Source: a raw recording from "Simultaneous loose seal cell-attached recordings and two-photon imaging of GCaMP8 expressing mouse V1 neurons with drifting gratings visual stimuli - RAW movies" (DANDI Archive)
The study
The authors test jGCaMP8 calcium sensors in layer 2/3 neurons of mouse primary visual cortex. Sensors are delivered by AAV (synapsin promoter); lightly anaesthetized mice view full-field gratings with the opposite eye while one neuron's action potentials are recorded by loose-seal pipette.

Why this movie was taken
It is one of many paired imaging and spike recordings, made to relate fluorescence to firing; it was not chosen for what it shows and may be uneventful. Cell bodies and neuropil express jGCaMP8f (brighter when calcium rises), about 90 µm deep. The recorded putative pyramidal neuron lies about 36% from the left and 60% from the top of each panel. Top: fluorescence. Bottom: dF/F against each pixel's 25th percentile, black -12.1%, white +59.4%. Pixels 0.42 µm. The clip covers 32.8 s in 201 frames, each averaging 20 raw frames (122 Hz; about 0.16 s), so faster changes are blurred. Smoothed; no motion or bleaching correction. Gratings (1 Hz): 90° 0.0-0.8 s, 315° 2.9-4.8, 135° 6.9-8.9, 90° 10.9-12.9, 180° 14.9-16.9, 270° 18.9-20.9, 315° 22.9-24.9 and 26.9-28.9, 360° 30.9-32.8.

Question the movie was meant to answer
Does fluorescence in the recorded neuron, other cells or neuropil change during the clip, when and where, and how does any change relate to gratings or spikes?

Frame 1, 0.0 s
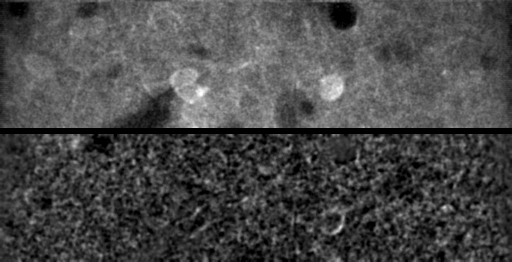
We are looking at layer 2/3 of mouse visual cortex, where excitatory pyramidal cells and scattered inhibitory interneurons sit in a felt of dendrites and axons, the neuropil. When a neuron spikes, voltage-gated channels admit calcium, which binds jGCaMP8f and brightens it; pumps and buffers then clear the calcium, so the signal decays within a fraction of a second. Many of these cells fire preferentially to particular grating orientations or directions, and the pipette asks how fluorescence follows spikes in one of them.

That neuron is a ring with a dimmer centre, as expected when sensor fills cytoplasm but is largely kept out of the nucleus. It abuts a second bright profile, and a dark wedge reaching it is probably the pipette, though a vessel is possible. The evenly filled soma farther right may carry sensor in its nucleus or express it strongly; brightness alone does not mean activity. Round dark gaps are probably vessels or unlabelled cells.

The 90° grating is already on, yet the tissue looks near baseline: the recorded soma does not stand out in dF/F, and neuropil shows only scattered speckle. The filled cell has a one-sided bright rim, better explained by slight tissue displacement than by calcium entry.

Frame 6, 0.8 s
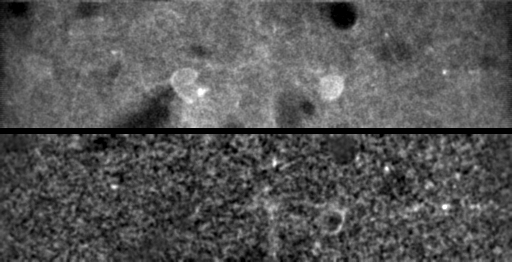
The neuropil as a whole probably becomes more active as the 90° grating ends, while the recorded neuron stays near baseline. Neuropil dF/F climbs about 6% between 0.0 and 0.8 s, and by 0.8 s several isolated puncta stand out, one to the left of the recorded cell and others far to its right. Layer 2/3 neuropil is known to respond to moving gratings in this area (PMC5519560), but a single presentation already under way at the first frame cannot exclude spontaneous activity. The puncta suit boutons, spines or dendrites cut in cross-section, where a little calcium entering a small volume gives a large fractional change.

A streak between the two bright somata, up about 27% at 0.8 s, could be an active dendrite, although slight tissue movement could add to it.

The recorded soma shows no sustained rise, so there is no sign of strong firing. The filled cell's rim is usually lopsided, favouring displacement, but it nearly closes at 0.2 and 0.8 s, so a modest cytoplasmic calcium rise sparing the nucleus remains possible.

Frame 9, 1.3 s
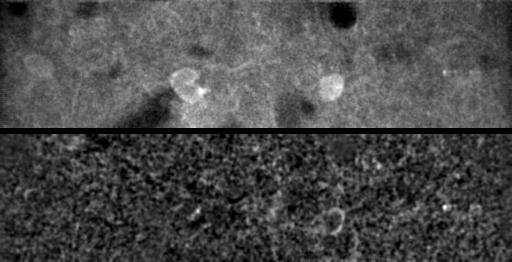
In the gap between gratings, neuropil activity falls back, leaving brief calcium signals in a few small elements. Neuropil dF/F drops from about 6% at 0.8 s to near zero by 1.3 s. The isolated puncta left of the recorded neuron and above and right of the filled cell are gone or nearly so by 1.0 s. Another far to the right flares at 1.0 s, weakens at 1.1 s and is lost by 1.3 s. This turnover suits short calcium entries into single boutons or spines, probably spontaneous since no stimulus is on. The rightmost punctum stays bright through 1.1 s before weakening, so it would need repeated calcium entry, unless it is a bright structure moving through focus.

The streak between the two bright somata outlasts the grating: it stays about 25% up at 1.0-1.1 s and is largely lost by 1.3 s. A rise and fall together with the surrounding neuropil makes an active dendrite or axon likelier than a moving edge. A short oblique streak right of the filled cell, clear at 1.1 s, could be another.

The recorded soma does not brighten as a whole; the streak at its notch with the neighbouring profile is probably edge displacement. The filled cell's rim outlasts the grating, and a soma at far left becomes better outlined, favouring a slight focus shift over calcium entry.

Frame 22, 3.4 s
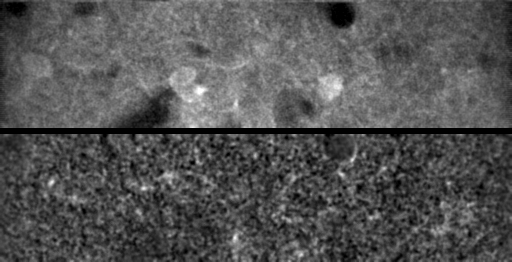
The neuropil probably begins to respond to the 315° grating, which came on at 2.9 s. Before it, activity stays sparse, and the persistent punctum at far right is lost between 1.6 and 2.0 s. By 3.1 s a branched element at far right and a patch below and left of the filled cell stand out. The strongest early signal comes at 3.3 s, about 0.4 s after onset, when a thin process above and slightly left of the recorded neuron flares by about 40%; a second element at far left brightens with it. By 3.4 s calcium signals are more numerous, including a diffuse patch at far right and a short process to the recorded neuron's lower right that also brightens in raw fluorescence. Such scattered signals suit dendrites and axons of differently tuned neurons recruited by visual drive, but one presentation cannot exclude spontaneous activity.

The tissue also shifts by about 0.3 µm: a crescent edges the round dark gap from 3.1 s and the somata change outline, so some faint signals may be displacement. The filled cell's rim fades by 2.8 s, before the grating, so its loss is not stimulus-driven. The recorded soma shows no clear rise, arguing against strong firing so far.

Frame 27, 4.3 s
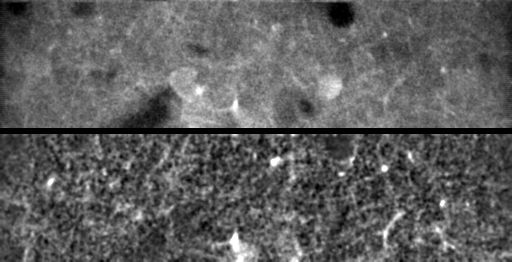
Calcium signals in the neuropil become more numerous during the 315° grating, probably because visual drive recruits axons and dendrites of several neurons; neuropil dF/F reaches about 10% at 4.3 s. The process above and slightly left of the recorded neuron, first active at 3.3 s, flares again to about 55% at 3.8-3.9 s and dips by 4.3 s, as repeated short calcium bursts would. Separate puncta, far left and on either side of the round dark gap, are bright by 4.1 s and stay so at 4.3 s; the far-left one nearly doubles in brightness.

The branched process to the recorded neuron's lower right dims at 3.8-3.9 s, then strengthens with a diffuse glow around its base. A curved process right of the filled cell also appears at 3.6 s, fades and returns at 4.1 s. Renewed calcium entry or 1 Hz grating modulation could do this, but their shared dip, while the far-left soma loses its outline, suggests focus drift contributes.

The recorded soma still shows no rise beyond that of the surrounding neuropil, so whatever drives these processes is not accompanied by strong firing there.

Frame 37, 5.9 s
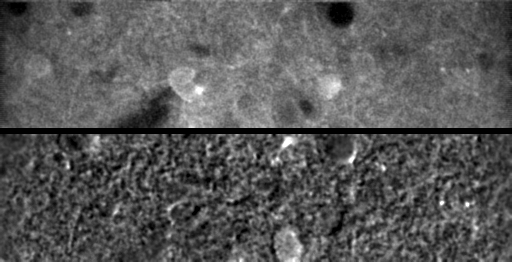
The 315° grating ends at 4.8 s, and calcium then falls in the processes it accompanied. The branched process to the recorded neuron's lower right peaks at 4.9 s, about 76% above baseline, halves by 5.1 s and is almost gone by 5.4 s. The process above and left of the recorded neuron flares at 4.4 s and most strongly at 4.9 s (about 72%), then falls just as fast. Both suit loss of visual drive followed by calcium clearance, though one trial cannot prove it. The upper process has now flared at 3.3, 3.9, 4.4 and 4.9 s, about twice per 1 Hz grating cycle, so modulation by the grating is possible.

The curved process right of the filled cell instead flares at 5.1-5.4 s, after the grating. Its divergence from the branched process weakens the earlier suggestion of shared focus drift.

A dim, soma-sized profile left of the small dark gap has strengthened slowly since about 3 s and stays raised at 5.9 s. Calcium throughout a weakly labelled soma is possible, but the rise follows a tissue displacement that reaches about 0.5 µm, so shift probably explains much of it. The recorded soma shows only a one-sided edge, consistent with displacement rather than strong firing.

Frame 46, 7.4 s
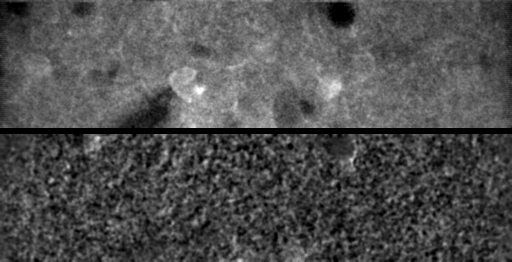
The tissue mostly returns to baseline, and the 135° grating, on from 6.9 s, has so far recruited little activity. In the preceding gap, the process above and right of the recorded neuron dims by 6.2 s, while puncta beside it last until 6.6 s. Two far-right puncta fade by 6.4 s, as another flares beside the round dark gap. This turnover suits spontaneous calcium entry into single boutons or dendrites.

After onset, two short elements flash at 7.2 s, one far left and one above and left of the recorded neuron, and are gone by 7.4 s. The second may be the process active during 315°, which shares this orientation, but its identity is uncertain.

The soma-sized profile peaks around 6.2-6.4 s, then fades to a dark disc by 7.4 s. Edge signals around the recorded and filled cells fade over the same period, so tissue returning to focus now seems likelier than calcium clearance, though prolonged firing remains possible. The recorded soma shows no whole-cell rise.

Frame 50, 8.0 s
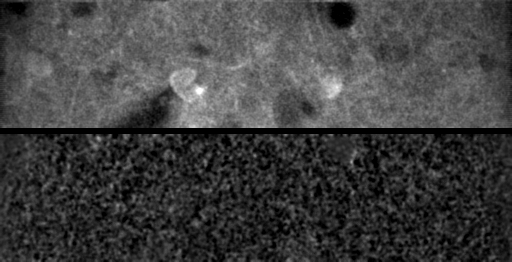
A short process above and slightly left of the recorded neuron probably takes up calcium again during the 135° grating. Two adjoining patches flash there at 7.5 s and are largely gone by 7.7 s; a fainter signal at 7.9 s barely exceeds the speckle. The rapid fall suits brief calcium entry followed by fast clearance and sensor unbinding in a thin dendrite or axon. The position resembles that of the element active at 7.2 s and during 315°, which supports, but does not prove, a process driven by this orientation. Flashes only about 0.3 s apart do not by themselves follow the 1 Hz grating cycle, so irregular or spontaneous firing remains possible.

Elsewhere the neuropil quietens, and dF/F is low almost everywhere by 8.0 s, so this grating has not recruited the scattered activity seen with 315°. The crescent beside the round dark gap persists to 7.9 s and then weakens, still best explained by edge displacement. The recorded soma keeps a clear ring without a whole-cell rise, giving no sign of strong firing.

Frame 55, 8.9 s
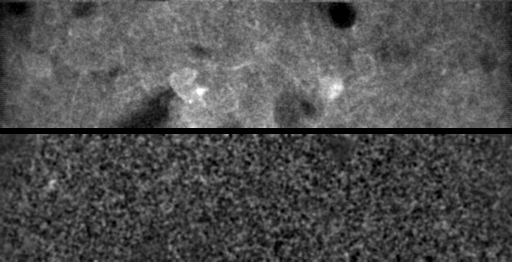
The 135° grating runs to its end with little recruitment of the local network: calcium stays near baseline in the recorded neuron and most of the neuropil. A small element beside the upper right margin of the far-left soma brightens at 8.9 s, probably calcium entering a bouton, spine or dendrite. It is in the same place as the far-left element that flashed at 7.2 s and during the 315° grating, which shares this orientation, so an orientation-tuned input is possible; its timing at the very end of the stimulus leaves spontaneous activity open. A faint patch above and slightly left of the recorded neuron at 8.7 s could be its previously active process, but it barely exceeds the speckle and adds little support for orientation preference.

The neuropil dF/F is slightly higher overall by 8.9 s than at 8.0 s. Weak, distributed synaptic and axonal calcium could do this, but a ring-shaped soma above and right of the filled cell also becomes clearer, so a small focus shift is a strong alternative. The recorded soma's ring looks less hollow, yet its dF/F does not stand out, again arguing against strong firing.

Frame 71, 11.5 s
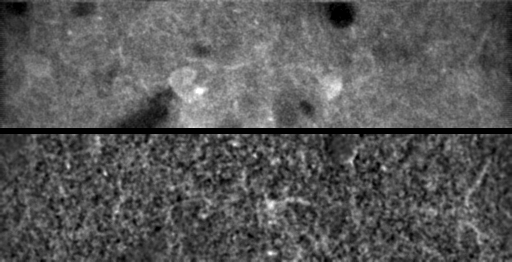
The 90° grating, on from 10.9 s, is accompanied by network activity about as strong as during the 315° grating. Before it, a compact spot just beyond the bright profile beside the recorded neuron produces the largest local flare so far: weak at 9.5 s, more than double its baseline at 9.8 s and fading at 10.0 s. With no stimulus on, this is spontaneous calcium entry into a bouton, spine or crossing dendrite. In stimulated boutons one spike raises jGCaMP8f by about 59% (PMC12045362), so a few spikes would suffice.

A weakly labelled neuron left of the small dark gap lights up as a rimmed disc at 11.0 s, peaks near 40% at 11.2 s and has fallen by more than half by 11.5 s. The tissue moves only about 0.1 µm meanwhile, so a short spike burst followed by calcium clearance is the better reading. Its rim was already visible at 10.8 s, so the event began before the grating.

Two far-right puncta, weakly active together near 9.7 s, flare again at 11.0 s, perhaps as boutons or spines of one process. By 11.5 s calcium spreads through neuropil: elongated processes at far right, an arched one above the now-quiet soma, and others left of the recorded neuron. The arched process starts at the streak seen during the first 90° grating, hinting at orientation preference. Visual recruitment is likely, although displacement contributes at the round gap's edge. The recorded soma shows no whole-cell rise.

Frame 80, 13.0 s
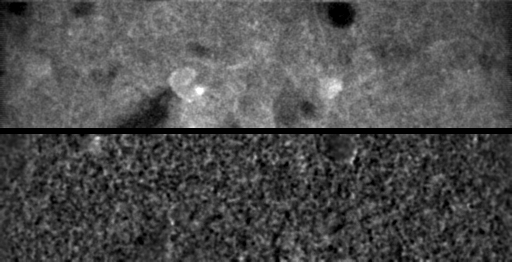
Calcium activity in the neuropil outlasts the early part of the 90° grating, then subsides before the stimulus ends at 12.9 s. Neuropil dF/F peaks near 9.5% at 11.8 s, when the arched process above the now-quiet soma and the lower far-right process are bright; the oblique process above the latter is already lost. By 12.5 s most of these signals are gone or weak. Response adaptation or brief bursts unrelated to the grating could explain this. Tissue displacement also contributes, because the recorded and filled cells both show bright edges with dark interiors at 11.8 s.

At 12.0 s the compact spot just beyond the bright profile beside the recorded neuron flares again, in the same place as at 9.8 s but about half as strongly, and is only a faint remnant by 12.3 s. Since it first flared with no stimulus on, the grating need not drive it; repeated spontaneous calcium entry into one bouton, spine or dendrite fits. A pair of far-right puncta lasts from 11.8 to 12.1 s, and a short process above the recorded neuron flashes at 12.8 s.

The recorded soma again shows no whole-cell rise, and neuropil dF/F is low by 13.0 s.

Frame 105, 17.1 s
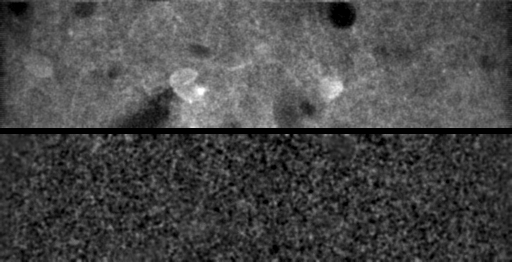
The weakly labelled neuron left of the small dark gap brightens again, this time before the 180° grating: faint at 13.6 s, a soma-sized ring about 25% up with a dimmer centre at 14.3 s, and near baseline by 16.0 s. Spontaneous firing could load its cytoplasm with calcium, but a signal this slow would need sustained spiking. The recorded neuron's outline is distorted at 14.3 and 15.1 s, yet in-plane displacement falls steadily over this period, so movement in depth and sustained firing both remain open. The rise cannot be a response to a stimulus starting at 14.9 s.

During the grating, the bright profile touching the recorded neuron rises to about 10% near 15.2 s, then flares abruptly at 16.2-16.4 s to at least 16% and decays by 17.1 s. The tissue barely shifts at that moment, so a burst of calcium entry is likelier than movement, and the 1 s spacing allows modulation by the 1 Hz grating. Two puncta, between the somata and at far right, flash at 16.7 s, while neuropil dF/F lifts by a few percent, consistent with weak network drive.

The recorded soma beside it shows no comparable rise and the pipette registers no spike, so the profile belongs to another cell or process.

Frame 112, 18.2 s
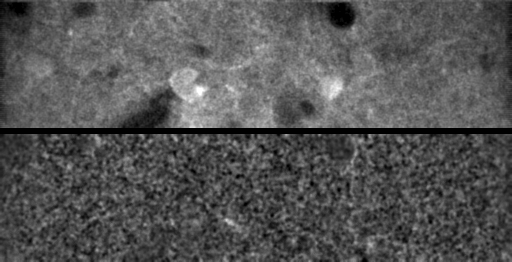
In the gap between the 180° and 270° gratings, the neuropil produces a few brief, local calcium signals, which are probably spontaneous because no stimulus is on. A punctum above and right of the far-left soma flares at 18.0 s in both raw fluorescence and dF/F, then drops back by 18.2 s. It was already a faint dot, so calcium entering one bouton or spine and clearing quickly fits well. A weaker, short element at far right appears in the same frame and is likewise lost.

At 18.2 s a short oblique process just right of the bright profile beside the recorded neuron brightens in raw fluorescence too, suggesting calcium in a dendrite or axon segment. A line beside the round dark gap now runs beyond its edge; it could be an active process, but the recurring crescent there favours displacement.

The recorded soma alternates between a closed ring and a notched one without brightening as a whole, consistent with slight movement and no strong firing.

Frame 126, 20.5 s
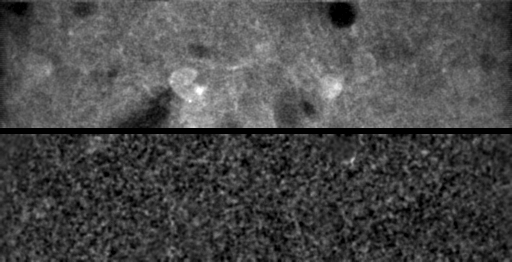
The recorded neuron fires two spikes early in the 270° grating, and its soma brightens with them. The pipette registers both spikes at 19.2-19.4 s, about 0.3-0.5 s after onset. The soma starts to brighten at 19.2 s, peaks at 19.4 s about 8% above its level just before, and settles by 19.8 s, its largest rise so far. Neuropil around it gains about 3% at the same moment, so roughly 5-7% is the soma's own; spread across the cell, this is small enough to be lost in the dF/F speckle. Calcium entering through voltage-gated channels during the spikes, then being cleared, explains it. Visual drive is plausible, but one trial cannot show it.

The network rises with it. Before onset, the oblique process beside the bright profile strengthens at 18.5 s, probably spontaneously. A short element left of and above the recorded neuron flares at 19.0 and again at 19.8 s. At 19.4 s, as the soma peaks, a compact spot flares above and right of the recorded neuron, with a curved process at far left and a short streak on the filled cell's upper left margin, and neuropil dF/F reaches about 8%. Visual drive to axons and dendrites could explain this cluster. A weaker spot near the first at 20.2 s is slightly offset and may be another element.

By 20.5 s dF/F is low almost everywhere despite the continuing stimulus.

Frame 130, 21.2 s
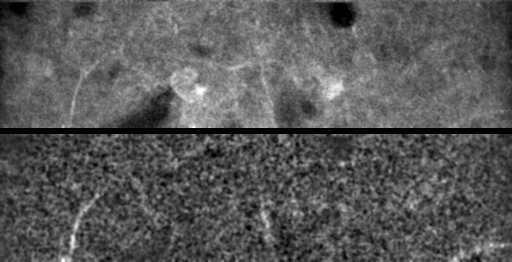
Network activity rises just after the 270° grating ends at 20.9 s, and several long, thin processes brighten with it. Neuropil dF/F climbs from near zero at 20.7 s to about 7% at 21.2 s. A curved, branching process left of the recorded neuron is barely traceable at 20.8-21.0 s, then gains about 37% at 21.2 s in both raw fluorescence and dF/F, along with a process beside the dark gap left of the filled cell (about 31%) and another at lower far right. Back-propagating spikes or local dendritic spikes could load whole branches with calcium this quickly.

The tissue stays within about 0.15 µm in plane and the filled cell changes outline only slightly, so a shared burst of calcium is now the likelier reading, although the recorded soma's change from a notched to a closed, mottled ring leaves room for a small movement in depth. One presentation cannot say whether this is a response to the grating's end or a spontaneous network event.

A spot beside the small dark gap at 20.8 s is briefer and suits local calcium entry. The recorded soma shows no rise beyond the neuropil's and the pipette registers no spike, so these processes are not firing as part of its output.

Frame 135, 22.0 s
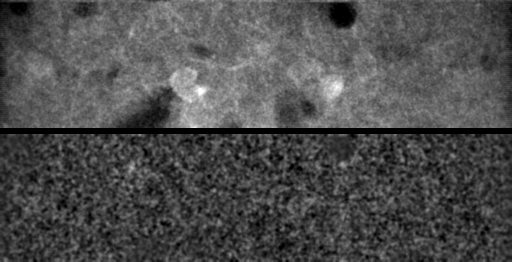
Calcium probably rises briefly in a weakly labelled soma touching the left side of the filled cell, or in a process crossing it, about 0.4 s after the 270° grating ends. A soma-sized patch, already faintly raised at 21.2 s, gains about 35% at 21.3-21.5 s, concentrates at its lower left margin and is nearly gone by 21.8 s, in both raw fluorescence and dF/F. That rapid rise and fall suits a short spike burst or local dendritic calcium entry followed by fast clearance. The soma's own ring is clearest at 22.0 s, after the signal ends, so a passing focus shift could contribute.

Neuropil dF/F peaks at about 11% at 21.3 s, so the burst belongs to a wider rise in activity. The curved process left of the recorded neuron fades in place over about 0.5 s and remains faintly traceable, as expected of calcium clearance. A hooked process at far left lasts only from 21.3 to 21.5 s. Spots above and left of the recorded neuron and just below the filled cell flash at 21.8 s, probably spontaneously.

By 22.0 s the tissue is near baseline. The recorded soma never brightens as a whole.

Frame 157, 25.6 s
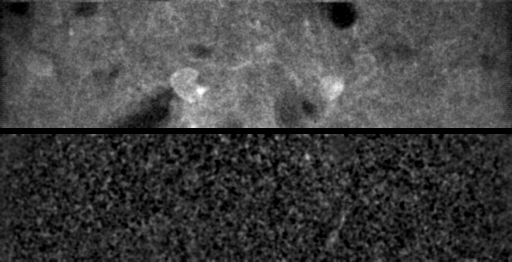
The process above and slightly left of the recorded neuron responds briefly to the repeated 315° grating, on from 22.9 to 24.9 s. It flares by about 30% at 23.5 s, when a thin branch running right from it is traceable as during the first 315° presentation, and again at 23.9 s, each time for a single frame. That is weaker than the 40-70% of the first presentation, as adaptation, a change of brain state or a slightly different focal plane could produce. Its return in the same place with the same orientation supports a visually driven dendrite or axon.

The grating recruits little else: neuropil dF/F stays low through 24.9 s, so most of the scattered activity from 3 to 5 s was not a reliable 315° response.

Before onset, a punctum farther above and left, which also flashed at 21.8 s, flares by about 70% at 22.6 s in both raw fluorescence and dF/F and is only a trace by 23.1 s. Its small size and fast decay suit a burst of calcium entry into one bouton or spine, and its timing makes it spontaneous rather than visually driven.

A thin streak along the filled cell's right margin appears from 23.1 s and at 25.6 s extends below the cell, after offset. Edge displacement is likeliest. The recorded soma becomes notched without brightening as a whole.

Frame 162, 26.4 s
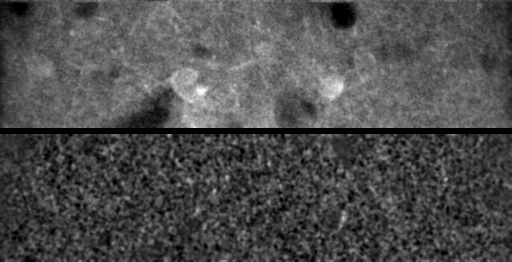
In the gap before the next 315° grating, the network stays quiet, with only a few weak local calcium signals that are probably spontaneous. A punctum below and left of the large dark gap at 25.6 s fades within a frame or two, as expected for a brief calcium entry into a bouton or spine. A thin process near that gap is traceable at 26.2 s but largely lost by 26.4 s; it could be a briefly active dendrite, though it barely exceeds the speckle.

The streak on the filled cell's right margin persists throughout, without the fast decay jGCaMP8f would show after a single calcium burst. Since it follows the cell's edge, displacement now seems still likelier. The recorded soma likewise closes its notch between 25.9 and 26.1 s, with a faint streak there and no whole-cell rise, suggesting a slight shift of the membrane or focal plane rather than strong firing.

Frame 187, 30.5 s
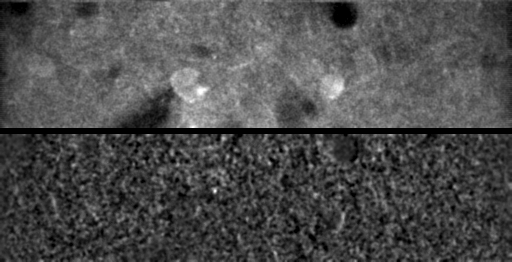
The process above and slightly left of the recorded neuron responds again to the 315° grating, on from 26.9 to 28.9 s. Its calcium signal rises within about 0.3 s of onset, with flares of about 30% near 27.2, 27.7-27.9 and 28.5-28.7 s, and is lost by 29.0 s. It has now been active in all three 315° presentations and, more weakly, during 135°, which shares this orientation, but in none of the gratings at other orientations so far. This makes an orientation-tuned dendrite or axon the best explanation, although responses have varied from about 70% to 30%.

Three puncta, far left, above the recorded neuron and beside the large dark gap, are bright at 27.1 s and gone by 27.7 s, suiting brief calcium entry into boutons or spines. The one above the recorded neuron was already bright at 26.9 s, too early to be clearly visual. Single puncta below and right of the filled cell at 29.2 s and beside the small dark gap at 30.5 s fall between gratings, so they are probably spontaneous.

The streaks at the recorded neuron's notch and the filled cell's margin persist, again favouring displacement. The recorded soma shows no whole-cell rise.

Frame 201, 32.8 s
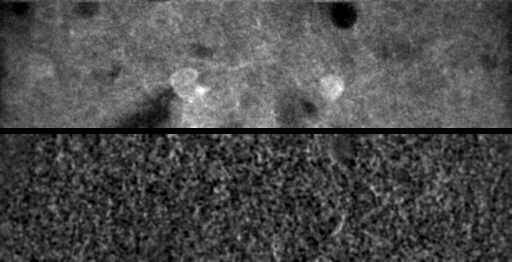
The 360° grating, on from 30.9 s, recruits only brief, scattered neuropil signals. The punctum beside the small dark gap, bright at 30.5 s, is lost at 30.8 s and flares again in the same place at 31.3 s, in raw fluorescence too. Repeated calcium entry into one bouton or spine fits, and since it was active before onset, the grating need not drive it.

The process above and left of the recorded neuron stays quiet, as expected if it prefers the 315°/135° orientation.

At 31.3 s a long oblique process left of the round dark gap brightens, followed at 31.7 s by several far-right puncta. A patch remains there at 32.0 s and is gone by 32.5 s. Visual drive is plausible, but one trial cannot separate it from spontaneous firing.

The filled cell's marginal streak strengthens around 32.0-32.5 s without the rest of the soma brightening, again favouring displacement. The recorded neuron ends as a clear, hollow ring with no whole-cell rise, and the pipette registers no spike during this grating.

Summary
Layer 2/3 neurons turn spikes and local dendritic or synaptic activity into calcium entry, which brightens jGCaMP8f until the calcium is cleared. In this clip, calcium activity was mostly brief and local, in puncta and short processes that are probably boutons, spines, dendrites or axons. Neuropil dF/F rose by about 6-10% during the first 315° grating (peak 4.3 s), at the end of the first 90° grating (0.8 s), during the second 90° grating (11.8 s) and just after 270° (21.3 s), when several long processes lit up together. Strong local events also occurred without a stimulus, the largest at 9.8 s beside the bright profile, where a spot more than doubled.

The recorded neuron brightened once, by about 8% at 19.4 s, with its only two recorded spikes (19.2-19.4 s). The tissue also shifted by up to about 1 µm over the clip, and the filled cell changed outline, so many rims and crescents report displacement.

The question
Yes for the recorded neuron: its soma rose at 19.2-19.5 s, about 5-7% beyond the neuropil around it, its largest rise of the clip and matched to its two spikes. The spikes fell 0.3-0.5 s after 270° onset, but one trial cannot show that the grating drove them. No other soma rise there stands out from its neuropil.

Other cells probably changed too. A weakly labelled soma rose about 40% near 11.2 s and another, beside the filled cell, about 35% at 21.3-21.5 s; the bright profile touching the recorded neuron flared at 16.2-16.4 s, when the recorded neuron did not spike.

The link between neuropil and gratings is modest overall. Mean neuropil dF/F is only about 1% higher during gratings, and repeated 315° gratings recruited little of it. Single processes show a clearer link.

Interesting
1. A process above and left of the recorded neuron was active in all three 315° presentations (3.3-4.9, 23.5 and 23.9, 27.2-28.7 s) and weakly in 135° (7.2 and 7.5 s), but in none of the five gratings at other orientations. If the four active gratings were random, that match would occur once in 126, although the process was picked after looking. It is probably an orientation-tuned dendrite or axon. Confidence is moderate; motion-corrected traces over many randomized trials would test it.

2. An arched process between the two bright somata brightened in both 90° presentations (0.8-1.1 and 11.5-11.8 s). It may prefer that orientation. Confidence is low, because the first presentation is cut short and the 270° response was no clearer than noise; more trials would decide.

3. The profile left of the small dark gap rose slowly to about 6.4 s and around 14.5 s but quickly at 11.2 s. Displacement follows much of the first rise but not the fast one, which is probably a spike burst; the 14.5 s rise is unsettled. Confidence is moderate for the burst and the first displacement; a calcium-insensitive marker or a recording from that cell would decide.

